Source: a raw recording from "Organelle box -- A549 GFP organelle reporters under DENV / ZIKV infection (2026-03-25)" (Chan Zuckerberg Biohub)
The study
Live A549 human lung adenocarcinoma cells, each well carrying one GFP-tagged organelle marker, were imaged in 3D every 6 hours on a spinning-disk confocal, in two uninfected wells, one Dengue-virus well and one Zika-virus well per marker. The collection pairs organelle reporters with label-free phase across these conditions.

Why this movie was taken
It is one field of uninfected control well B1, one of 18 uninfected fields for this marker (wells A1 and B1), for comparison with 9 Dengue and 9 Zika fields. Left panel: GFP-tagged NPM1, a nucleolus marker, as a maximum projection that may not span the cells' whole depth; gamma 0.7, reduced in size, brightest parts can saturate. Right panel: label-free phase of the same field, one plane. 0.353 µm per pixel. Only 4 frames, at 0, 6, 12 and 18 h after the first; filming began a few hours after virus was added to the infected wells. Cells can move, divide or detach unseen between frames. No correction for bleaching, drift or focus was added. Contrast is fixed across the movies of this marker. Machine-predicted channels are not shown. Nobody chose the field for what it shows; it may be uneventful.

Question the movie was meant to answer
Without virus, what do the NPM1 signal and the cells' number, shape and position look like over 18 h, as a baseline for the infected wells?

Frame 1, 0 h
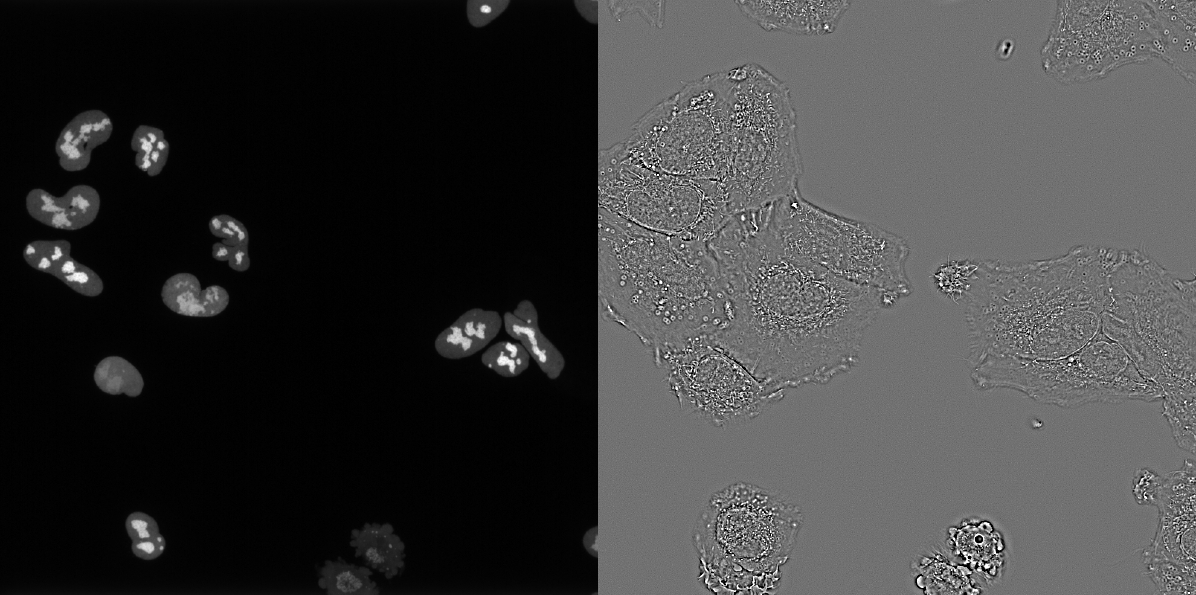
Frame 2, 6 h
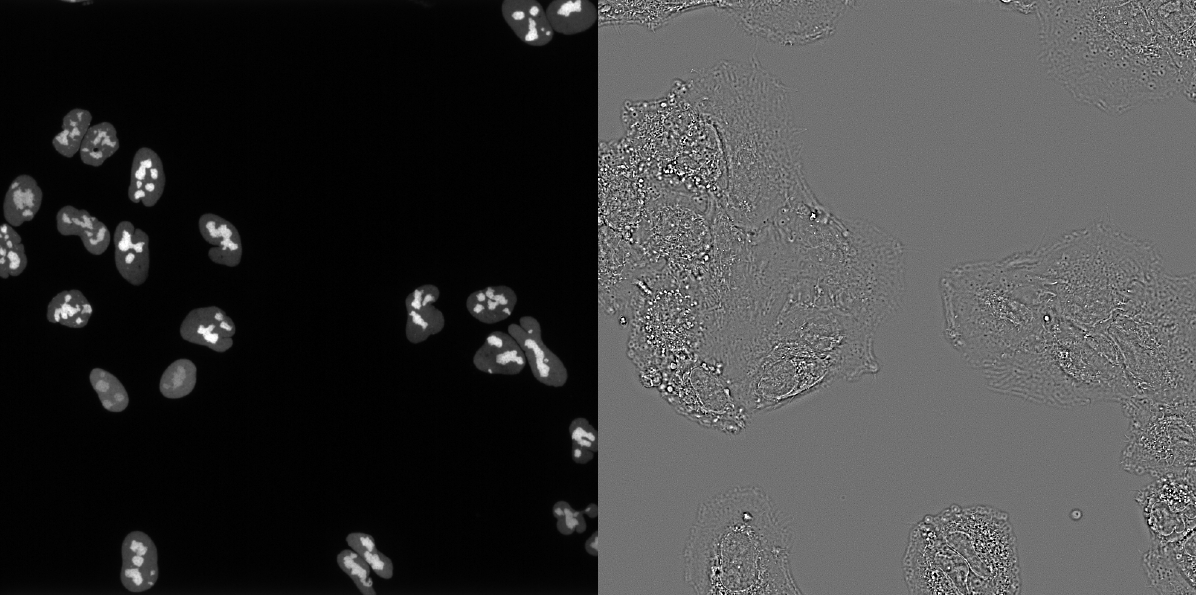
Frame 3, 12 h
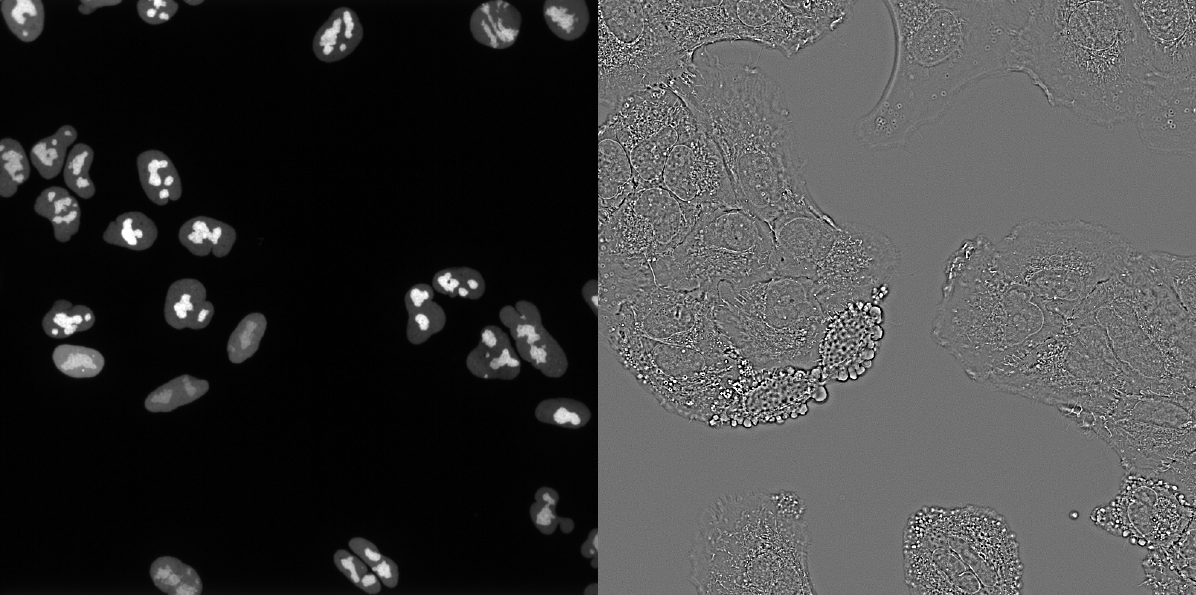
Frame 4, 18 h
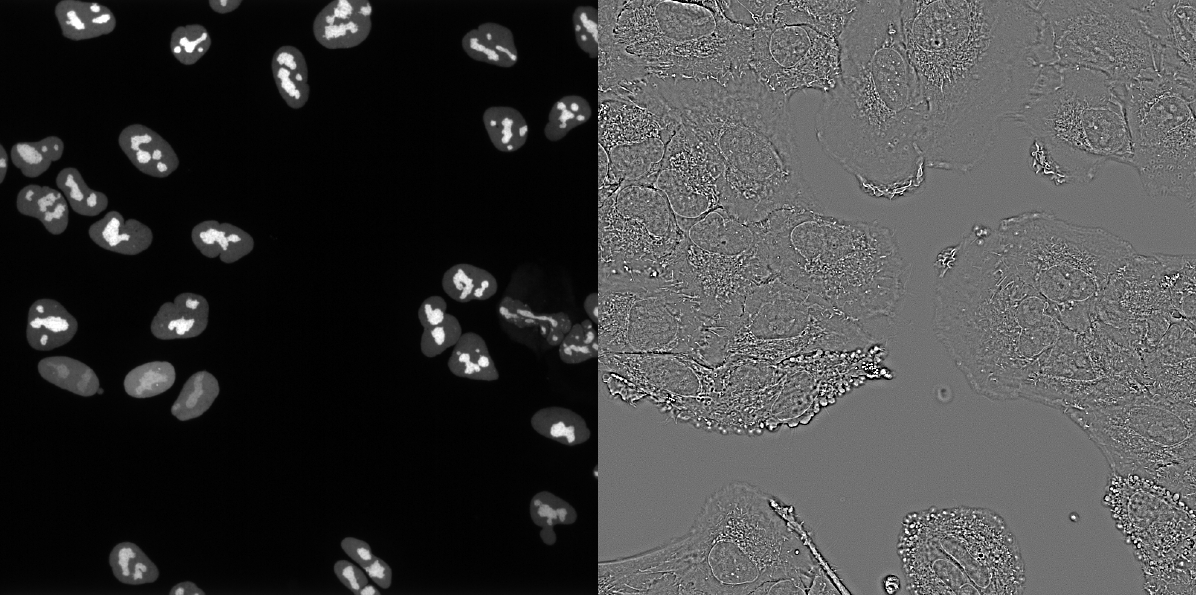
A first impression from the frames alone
Weak nucleolar concentration of NPM1 appears to persist through a division for about 18 h. Seen: one nucleus at 0 h holds NPM1 almost evenly, with faint nucleolar patches. At 6 h two nearby nuclei share this pattern, and two similar marginal nuclei remain at 12 and 18 h while neighbours keep sharp nucleoli. Known: NPM1 exchanges quickly between nucleolus and nucleoplasm and nucleoli are rebuilt after mitosis, so a transient cell-cycle state should have reset. Inference: something inherited lowers NPM1 partitioning, such as low rRNA synthesis, a chronic stress state, altered NPM1 modification or oligomerisation, or a variant reporter. Lineage is inferred across 6 h gaps.

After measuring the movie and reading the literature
A distinct minority of cells under-concentrate nucleolar NPM1
In uninfected fields of this lung-cancer reporter line, 6 to 9 nuclei per time point (6 of 61 to 9 of 94) form a separate group that concentrates the nucleolus marker NPM1 only about 1.7-fold instead of about 4.6-fold; the state mostly lasts from frame to frame, while its passage through a division and its cause remain unproven.

NPM1 normally concentrates in nucleoli while exchanging with the nucleoplasm. The first reader saw a marginal nucleus with weak nucleolar NPM1 that seemed to pass this state to two daughters. The tests that would settle the cause (endogenous NPM1, rRNA synthesis, the reporter's sequence) cannot be run here, and the division itself was not filmed.

The pattern is real. The 0 h nucleus concentrates NPM1 1.41-fold and the 6 h pair 1.66- and 1.67-fold; weak nuclei remain at 12 and 18 h, against field medians of 4.2-5.6. A third weak nucleus, probably from off-field, appears at 12 h. The 6 h pair is the closest match of 144 weak pairs, which supports sisterhood. The supposed mother is small, however, and this is one candidate division, so inheritance is likely but not shown.

These cells are not isolated. All six movies, from four wells, contain them. Taking each time point alone and removing hazy post-mitotic nuclei, 15 of 85, 14 of 103, 20 of 124 and 24 of 144 nuclei are weak, and in uninfected fields 6 of 61 to 9 of 94. Two groups fit better than one at all four times, with only one to three nuclei between them. Mean signal is equal, so NPM1 is redistributed and not more abundant. Of 28 links starting from a weak nucleus, 21 stay weak against 4.6 expected by chance. Most of the 12 class changes look like post-mitotic cells or mislinked neighbours, but at least two are unresolved.

The maximum projection could hide nucleoli outside its depth, but that would not raise the nucleoplasm, and nucleolar patches are visible. Saturation, gamma and threshold choice do not close the gap. A brief cell-cycle state is disfavoured.

I favour a subclone, perhaps with a variant reporter. Imprecise tagging yields mixed alleles, and changes at NPM1's C-terminal tryptophans or pentamer interface weaken nucleolar retention. How this line was made is not stated. Two results count against a simple tag defect: weak cells are grainier at all four times and have smaller nuclei at three, and clustering, expected of a clone, is clear at only two of four times. A lasting stress state therefore remains a serious rival.

The nearest paper opened, PMC5133708, shows NPM1 release under acute stress; what is left as new is a spontaneous two-class minority in an untreated reporter line. Its practical meaning is a caution: this baseline contains cells that could be mistaken for virus-induced NPM1 release. The infected fields hold more of them, but one field per virus cannot show an effect.

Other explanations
1. Chronic stress or another lasting physiological state releasing NPM1 (about 33%).
- For: grainier cells at 4 of 4 times and smaller nuclei at 3 of 4; beaded edges; stress-induced release is established; clustering is mixed.
- Against: few intermediates, similar R across wells, mostly persistent. Not excluded.

2. Transient cell-cycle state (about 8%).
- For: 3 hazy post-mitotic nuclei scored weak in un1_2; at 0 h in the main movie x193,y296 had R 2.17 and no weak successor was identified.
- Against: removing hazy nuclei leaves the two classes; weak nuclei are present at all four times in un2_2 and ZIKV_4 and several can be followed.

3. Projection, focus or display artefact (about 4%).
- The maximum projection could hide nucleoli outside the imaged depth, but that would not raise the nucleoplasm (0.222 v 0.139), and patches of normal area fraction (0.28 v 0.27) are visible. Raw stacks were not available.

4. Overexpression saturating nucleoli (about 5%). Against: equal mean and lower nucleolar signal.

5. Concerning the main-movie lineage only: unrelated cells (about 30%). For: 6 h gaps, small mother, a third weak cell migrating in. Against: closest match of 144 pairs.

6. Virus: infected fields hold more weak nuclei (9/24, 8/34, 13/45, 15/50 by time), but one field per virus cannot separate infection from patchiness, and uninfected fields have them too.

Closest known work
Nearest: PMC5133708 (opened, selected passages). Same: GFP-NPM1 moves from nucleolus to nucleoplasm in single live cells, and the W288/W290 alanine mutant is nucleoplasmic. Differs: acute stress or engineered mutants. Left as new: a spontaneous, two-class, mostly persistent minority in an untreated reporter line.

PMC13663732 (opened, passages). Same: tyrosine phosphorylation breaks pentamers and nucleolar integration. Differs: phospho-pools, mutants and UV, not a persistent cell class.

PMC5838202 (opened, passages). Same: nucleolar and nucleoplasmic NPM1 are distinct pools, and a monomeric mutant loses RNA binding. Differs: bulk biochemistry.

PMC12075812 (opened, passages). Same: CRISPR tagging leaves imprecise integrations, a route to variant reporters. Differs: other genes; the archive's tagging method is unknown.

PMC7211847 (abstract only): heritable motility in cancer lines, no nucleoli. PMC4786410, PMC5827731, PMC6265330 and PMC5707013 (abstracts only): NPM1 phase separation and splice variants; leads only.

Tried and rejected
- Overexpression: equal mean signal.
- Saturation, gamma, black point, threshold choice: do not remove the gap.
- Repeated cells inflating the two classes: tested per time point, the classes remain.
- Post-mitotic haze: only 3 weak detections removed.
- ZIKV_4 top nucleus as a second clean division: not accepted; mother area 1313 is below both daughters (1482, 1348), so a cell may have entered from above.
- Proportional nucleolar and nucleoplasmic levels as proof of one variant protein: downgraded, partly built into the class definition.
- Pooled clustering test: downgraded, mixed per time point.
- Virus effect: not testable with one field per virus.
- The phase difference was found after looking, and its SD also rises with cell thickness.

